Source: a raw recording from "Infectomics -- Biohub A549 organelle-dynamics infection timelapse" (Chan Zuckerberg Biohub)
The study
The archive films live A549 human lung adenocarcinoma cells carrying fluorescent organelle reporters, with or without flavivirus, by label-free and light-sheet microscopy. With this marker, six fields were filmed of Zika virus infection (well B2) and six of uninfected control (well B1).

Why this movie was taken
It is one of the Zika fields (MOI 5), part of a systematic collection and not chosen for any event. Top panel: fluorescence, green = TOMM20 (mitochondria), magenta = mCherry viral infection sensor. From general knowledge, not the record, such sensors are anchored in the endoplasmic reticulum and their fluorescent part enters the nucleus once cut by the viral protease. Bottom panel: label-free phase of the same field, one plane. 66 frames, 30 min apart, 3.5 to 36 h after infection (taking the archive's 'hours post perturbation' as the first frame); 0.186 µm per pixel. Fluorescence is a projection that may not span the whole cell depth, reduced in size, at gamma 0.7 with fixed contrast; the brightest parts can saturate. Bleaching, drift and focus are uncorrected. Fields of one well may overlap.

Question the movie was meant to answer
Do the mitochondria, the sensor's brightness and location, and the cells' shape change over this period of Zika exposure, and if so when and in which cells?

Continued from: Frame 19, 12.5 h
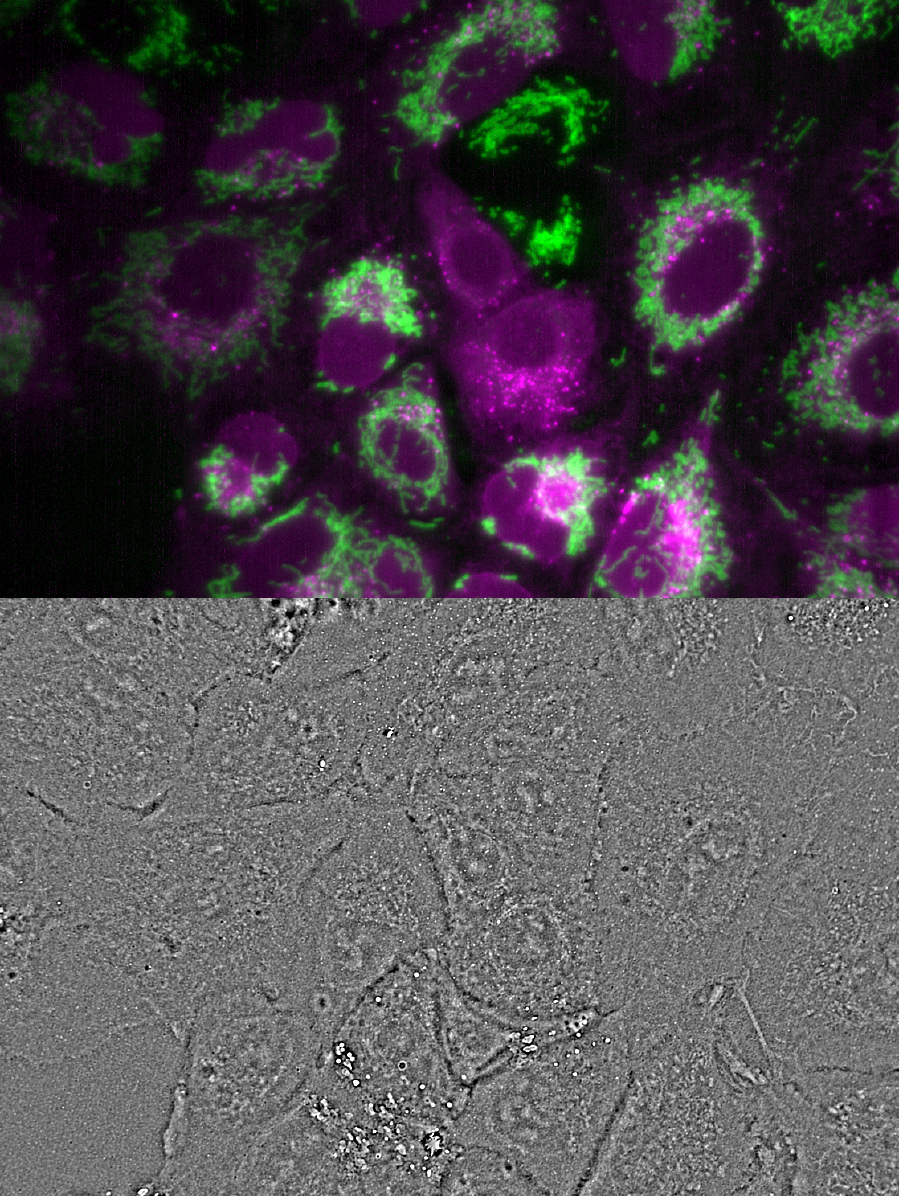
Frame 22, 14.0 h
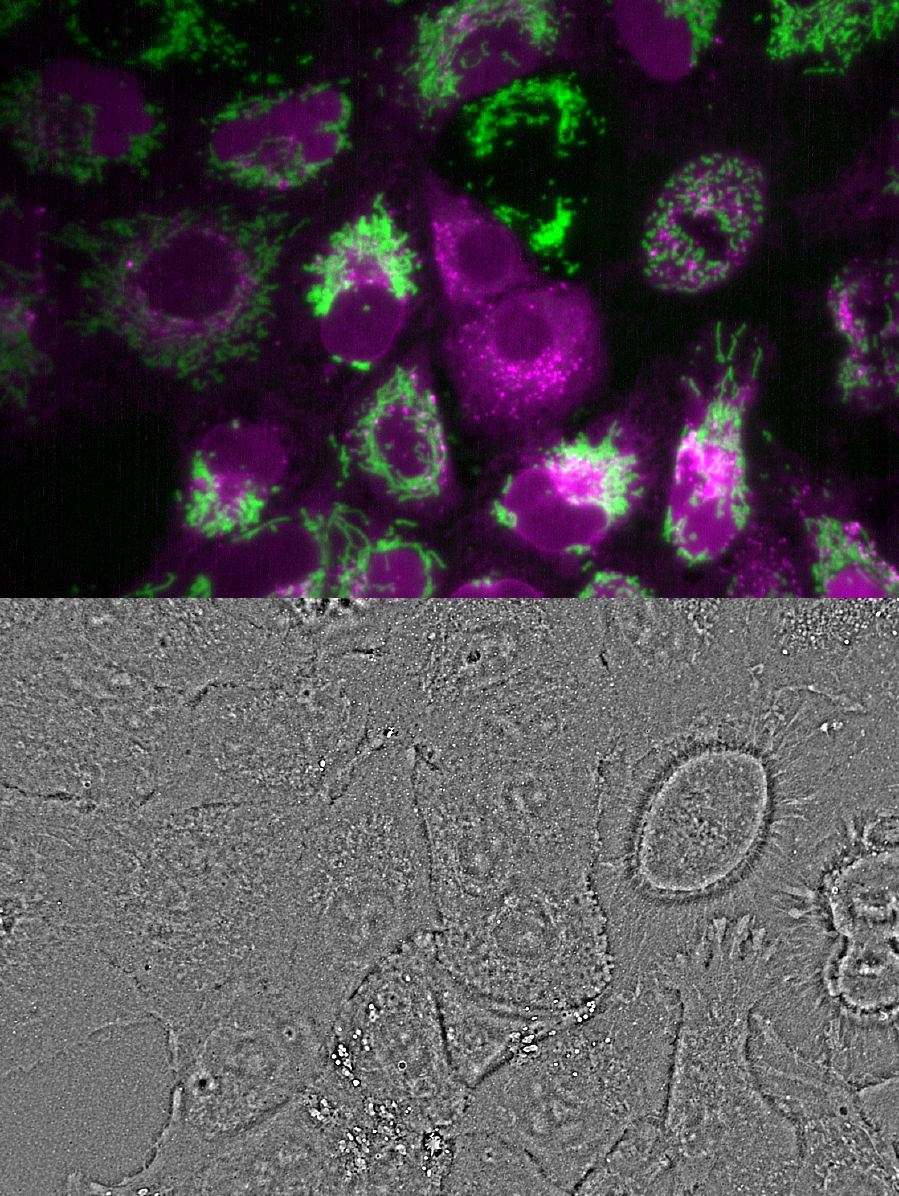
Three more cells enter or pass through mitosis, so part of this population is still cycling 14 h into Zika exposure. The large cell right of the sensor-bright pair stays flat until 13.5 h, then by 14.0 h is an oval body held by radial retraction fibres. Its ring of mitochondria has become short fragments spread through the cytoplasm, its distinct nuclear mCherry is gone, and a central bar excludes both markers, probably the chromosomes at or near metaphase.

The right-edge cell goes from flat at 13.5 h to two lobes with a waist at 14.0 h, as in cytokinesis, with mitochondria and puncta in both halves.

The tapered lower cell rounds at 13.0 h. By 13.5 h a smaller cell with a nucleus occupies its place, probably one daughter; its sister cannot be securely identified. By 14.0 h this cell sends long tubules toward a ruffled edge, so mitotic fragmentation reverses quickly.

The first interphase nuclei now stand out. The nucleus of an elongated cell at upper left brightens modestly, and a cell entering at the lower-right corner carries a nucleus about three times as bright as most. Most other nuclei are unchanged, so sensor cleavage may be starting in single cells.

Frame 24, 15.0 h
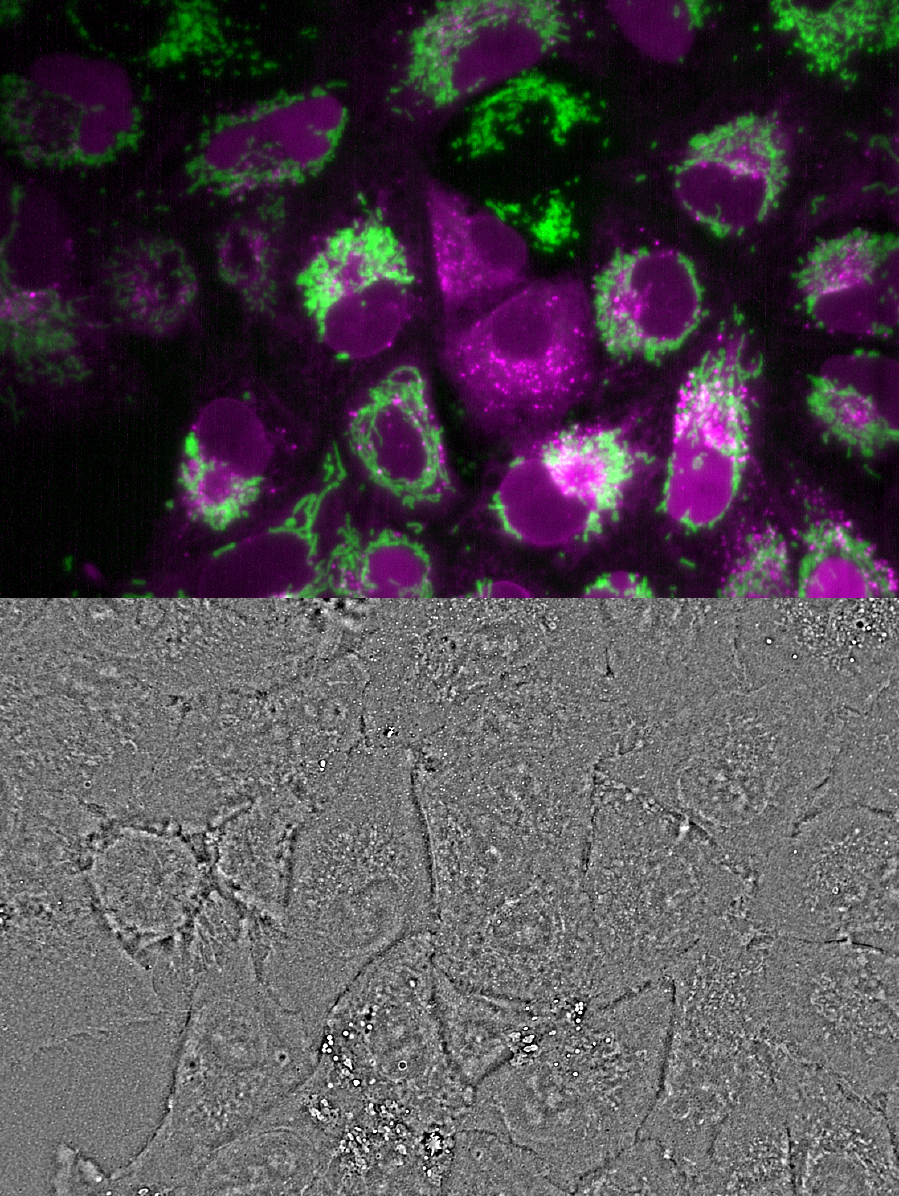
The metaphase cell right of the sensor-bright pair has divided, confirming the chromosome reading of its central bar. By 14.5 h two flattening daughters lie apart, with short mitochondria radiating around faint nuclei and puncta clustered near the centre. By 15.0 h both nuclei are larger and filled with mCherry, and mitochondria mass mainly on one side. The right-edge pair also separates and its nuclei refill, so re-import after mitosis takes roughly half an hour to an hour here and needs no new viral cleavage.

The large cell at left, with the broad mitochondrial ring, probably divides too. At 14.5 h its margins draw in and its nuclear mCherry becomes indistinct; by 15.0 h two adjoining bodies occupy its place, each with its own mitochondria and a dim centre. Rounding was not captured, and their unequal profiles may partly reflect different spreading.

The lower tapered cell replaces its ruffled front with a smoother edge, and its folded nucleus becomes oval. That nucleus is about 1.6 times as bright as its mother's before division, and the corner cell's is brighter still. Smaller nuclei can concentrate mCherry, but the freshly refilled daughters nearby stay much dimmer, so early sensor cleavage is possible in these two.

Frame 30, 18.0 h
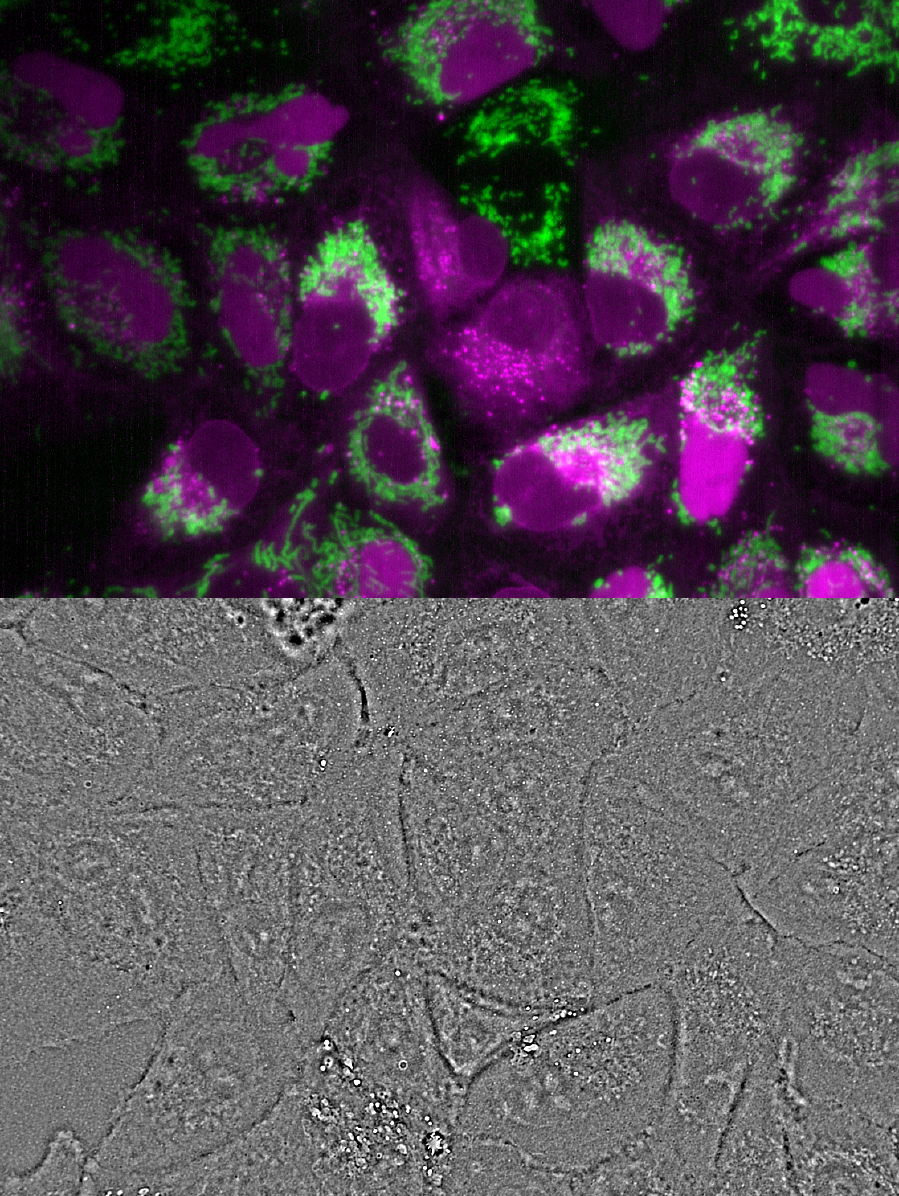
Several cells now raise nuclear mCherry steadily, while others do not, as expected if the sensor is being cut in a subset. Between 15.0 and 18.0 h the nucleus of the narrow cell at lower right brightens about 1.7-fold, and those of the corner cell, a small cell at the lower edge, the elongated cell at upper left and the top-centre cell about 1.4- to 1.7-fold. The large lower cell, the cell left of the sensor-bright pair and the daughter to its right hardly change, so the rise is not field-wide. The timing suits Zika protease: another such sensor in A549 cells turned nuclear from 8–9.5 h onward (PMC5850402). The narrow cell also shortens, so a thicker nucleus may add to its rise, and its mitochondria pack into a shorter, more granular cap. The upper-left nucleus begins to bulge at one end.

The left pair flattens by 15.5 h with large mCherry-filled nuclei, confirming division. The lower TOMM20-bright daughter disperses its compact mitochondrial mass from 17.0 h into short rods around its dark nucleus, so that gathering was reversible, arguing against progressive collapse.

The bleb-like body at the upper edge has enlarged and persists as a vacuolated, refractile structure, favouring a dying cell over ruffling; its infection status is unknown.

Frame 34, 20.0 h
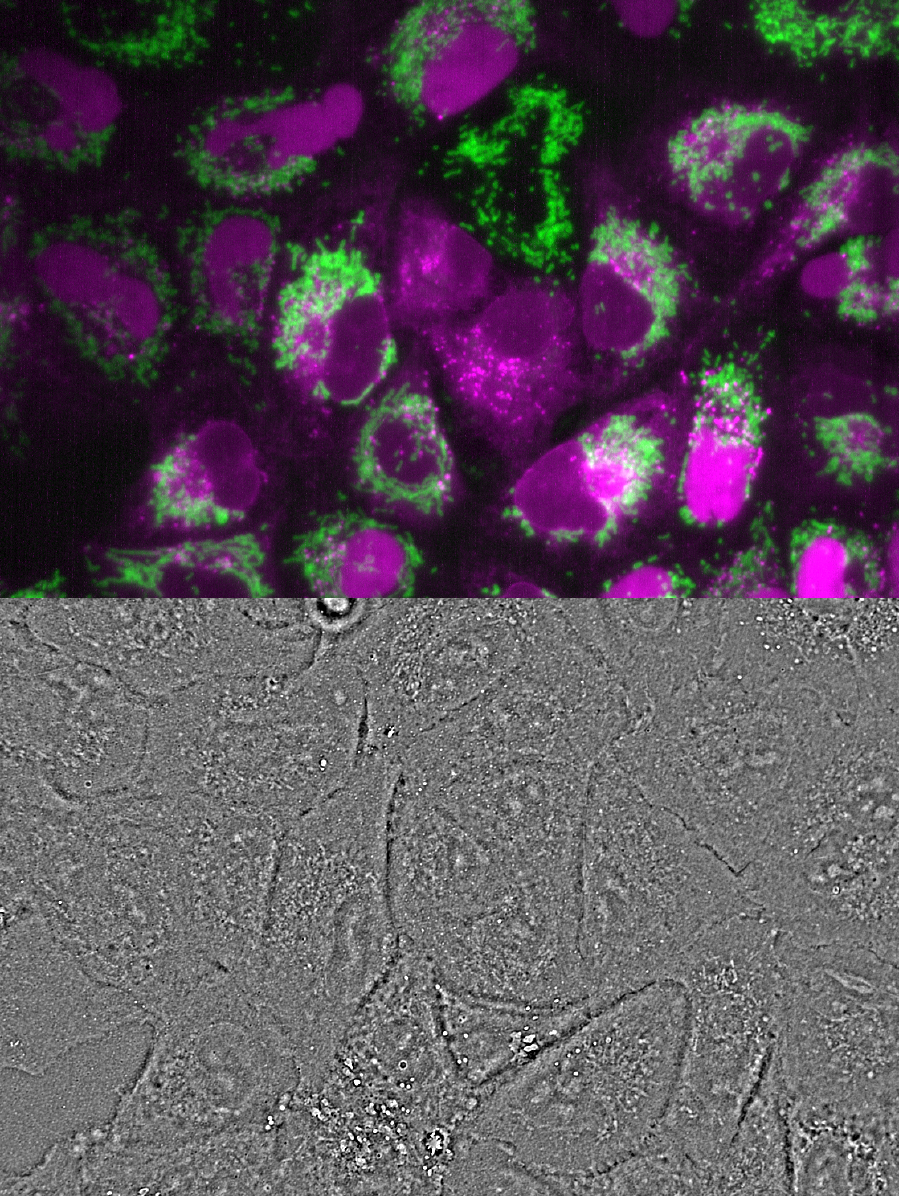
Nuclear mCherry keeps rising in the subset of cells that had begun to brighten. The top-centre nucleus gains about 60% in two hours and stands about four times above its level at 11 h; the elongated upper-left cell, the lower-edge cell and, more weakly, the far upper-left cell also climb. The narrow lower-right cell stays flat and its nucleus reaches saturation, so a further rise cannot be judged; the corner cell below it does the same. The large lower cell and the cells on either side of the sensor-bright pair stay level, so activation is cell by cell and is not a change in illumination or focus.

In the left pair, one daughter's nucleus, still oval at 19.0 h, pinches into a dumbbell by 20.0 h. The cell stays spread, so this is deformation of an interphase nucleus rather than division.

The cell left of the sensor-bright pair repositions its nucleus, mainly between 19.0 and 20.0 h. The nucleus shifts from below its mitochondria to beside them, and a thin mitochondrial strand wraps its far side, probably through microtubule motors and actin as the cell repolarizes.

The upper sensor-bright cell shortens its taper and gathers its puncta. The TOMM20-bright daughters keep short rods. The vacuolated body at the upper edge now shows only a refractile sphere, partly out of view.

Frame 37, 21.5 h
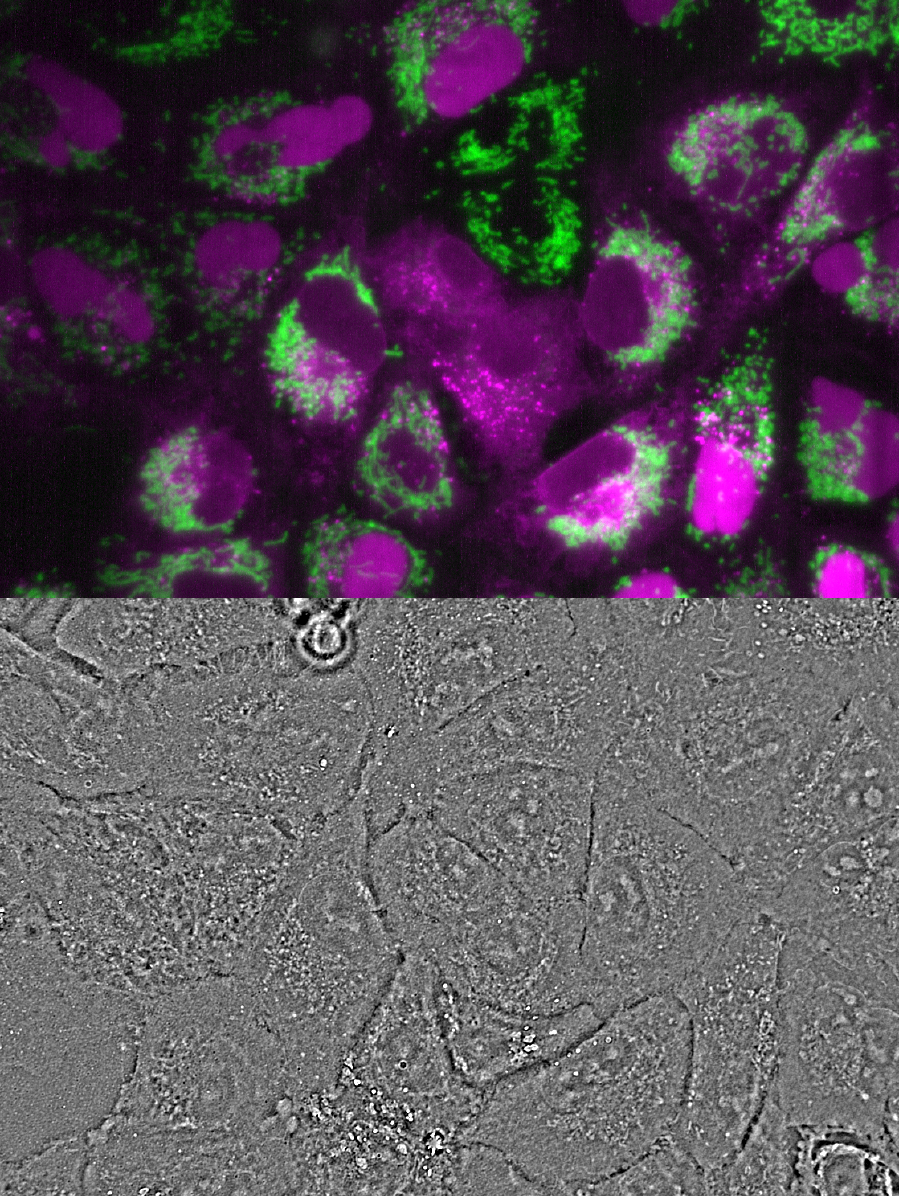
The two daughters at left begin to look damaged: from about 20.5 h their cytoplasm turns coarse and granular, spreading across both by 21.5 h. The left daughter's dumbbell nucleus narrows at its waist, and its mitochondria are sparse and short. With moderately bright nuclei, these cells could be infected, though stress of another kind is possible.

The corner cell at lower right is probably contracting under stress. Its margin becomes a thick refractile outline from 20.5 h, yet its compact nucleus stays filled with mCherry. Mitotic envelope breakdown would have released that signal, so division is unlikely. The narrow cell above keeps its saturated nucleus, stays flat, and still has short, granular mitochondria.

The flat right-edge cell, which had a distinct nucleus until 19.5 h, shows only diffuse mCherry at 20.0 h and has its nuclear signal back by 20.5 h, with a second body beside it from 21.0 h. Because it never rounds, a brief nuclear-envelope rupture fits better than division; its moderate level leaves viral cleavage open.

Two cells reorient internally: mitochondria and the dense mCherry cluster sweep from beside to below the large lower cell's nucleus, while the cell left of the sensor-bright pair moves its nucleus above its main mitochondrial mass. The brightened top-centre and upper-left nuclei hold their level.

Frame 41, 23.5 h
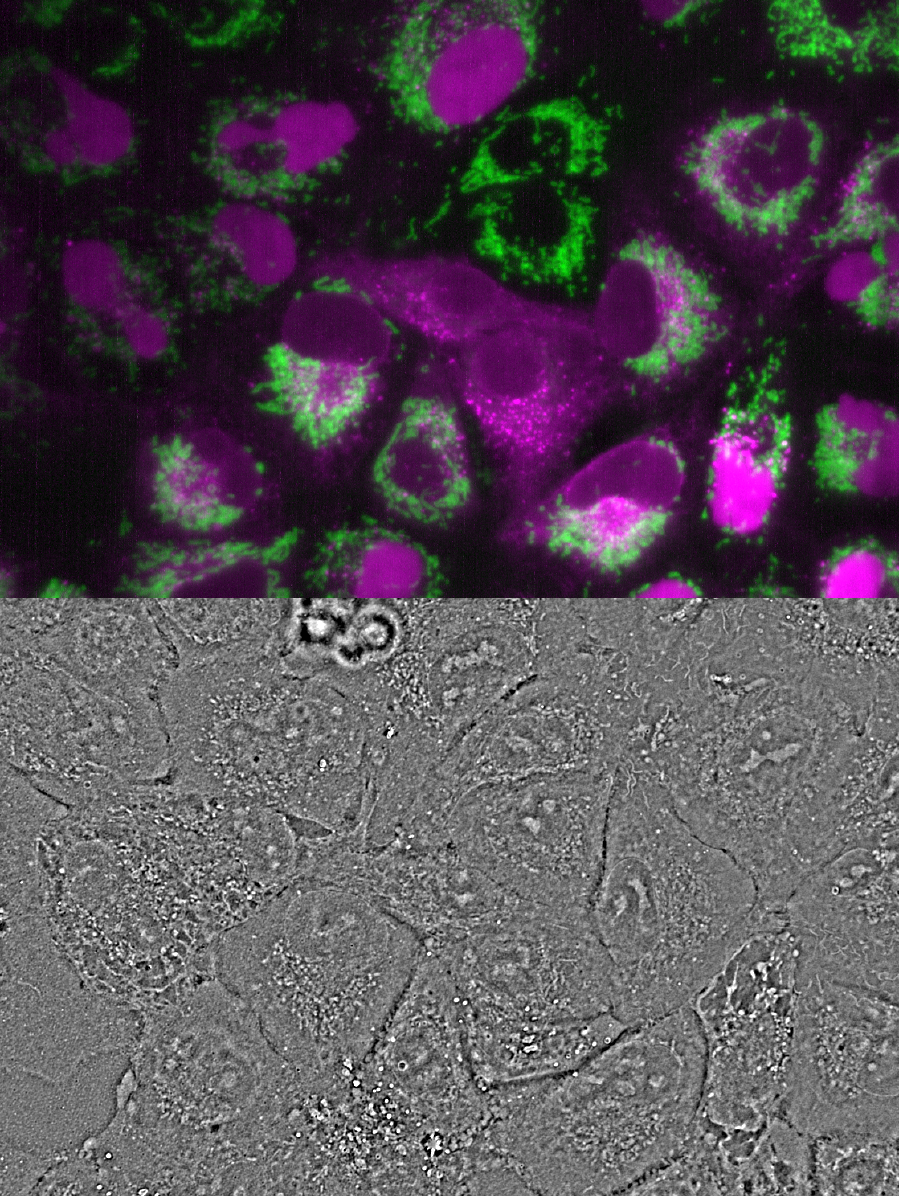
The narrow lower-right cell, with the brightest nucleus, now shows damage or strong stress. Its flat outline becomes uneven and thick-edged from 22.0 h, and by 23.5 h it is wrinkled, with vacuole-like spaces. Its short mitochondria thin out and separate around dark gaps, while enlarged mCherry puncta end up capping the saturated nucleus. Because nuclear brightening came hours earlier, protease activity followed by vacuolation of the ER, reported for Zika in other cells (PMC6971992), is plausible. Stress unrelated to virus, with swollen endosomes or lysosomes, is not excluded.

The left pair worsens in parallel: its cytoplasm coarsens into a mesh of granules and gaps, and the left daughter's nucleus has pinched almost into two unequal bodies without the cell rounding.

The corner cell loses its thick refractile rim by 23.5 h but keeps its bright nucleus, so its contraction was at least partly reversible. Neighbours without brightened nuclei stay flat: the large lower cell and the cell left of the sensor-bright pair merely gather their mitochondria below their nuclei. The upper TOMM20-bright daughter again shows some longer, connected mitochondria. The body at the upper edge comes back into view as several refractile spheres.

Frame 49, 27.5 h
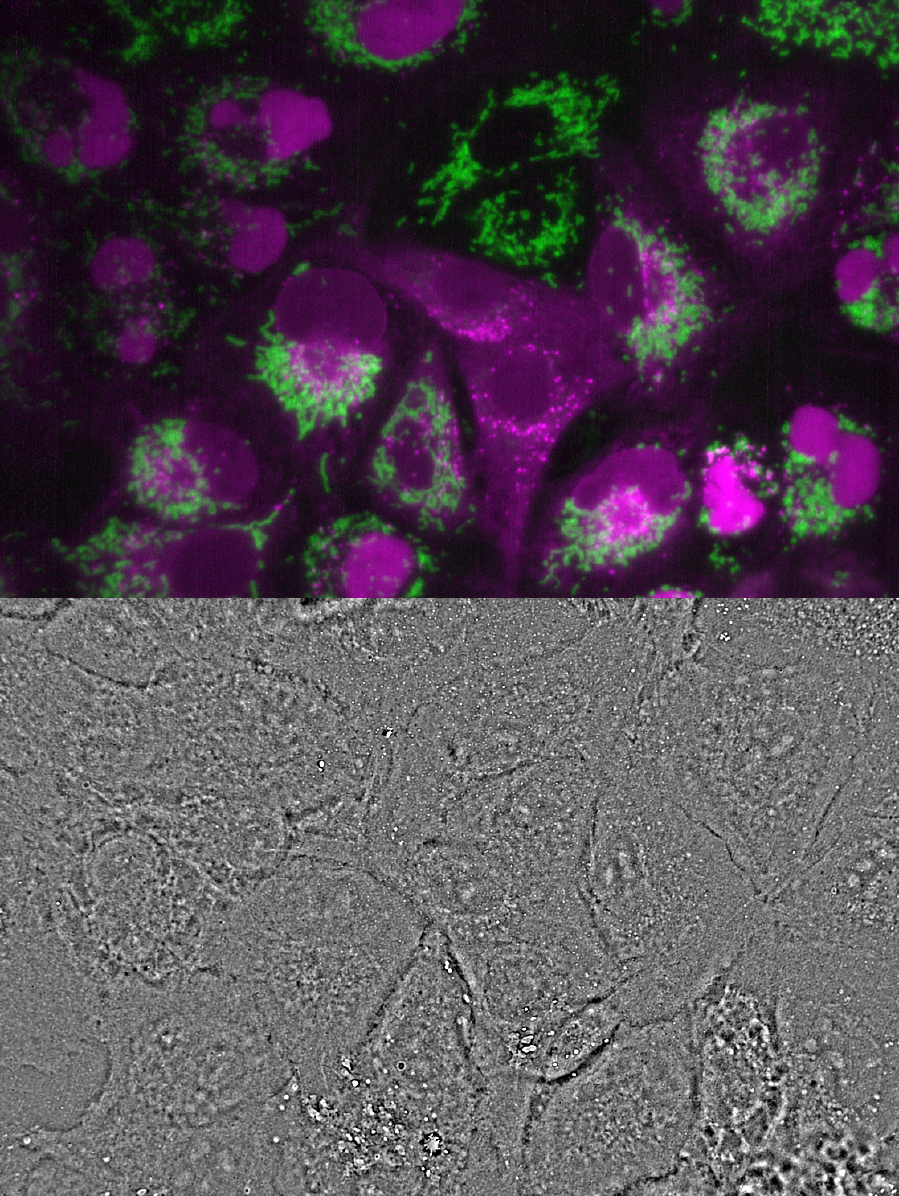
The narrow lower-right cell is deteriorating and may be dying. Its mitochondria, already short, become sparser around vacuole-like spaces, and by 27.5 h the file leading up from the nucleus is lost. The nucleus shrinks from an oval to an irregular, notched body, still near saturation, with enlarged puncta above it. Retained nuclear mCherry argues against full membrane rupture. Condensation or indentation by vacuoles could explain the shape.

The corner cell also becomes coarsely vacuolated from about 26.0 h, so its earlier recovery did not last. Its bright nucleus disappears between 27.0 and 27.5 h, by leakage or by leaving the field. The left pair has a reticulated cytoplasm by 25–26 h, with one nucleus now in two separate bodies, and a similar mesh shows at the margin of the far upper-left cell by 26.0 h. Damage thus gathers in cells whose nuclei had brightened. The right-edge cell's nuclei brighten about 1.5-fold, a later riser whose mitochondria are still dense.

The lower sensor-bright cell narrows into a tail as gaps open beside it, and its puncta spread around the nucleus, probably reflecting retraction; its nucleus is still no brighter than its cytoplasm. Cells with steady, dim nuclei keep intact mitochondrial networks; focus loss from 27.0 h makes phase texture unreliable.

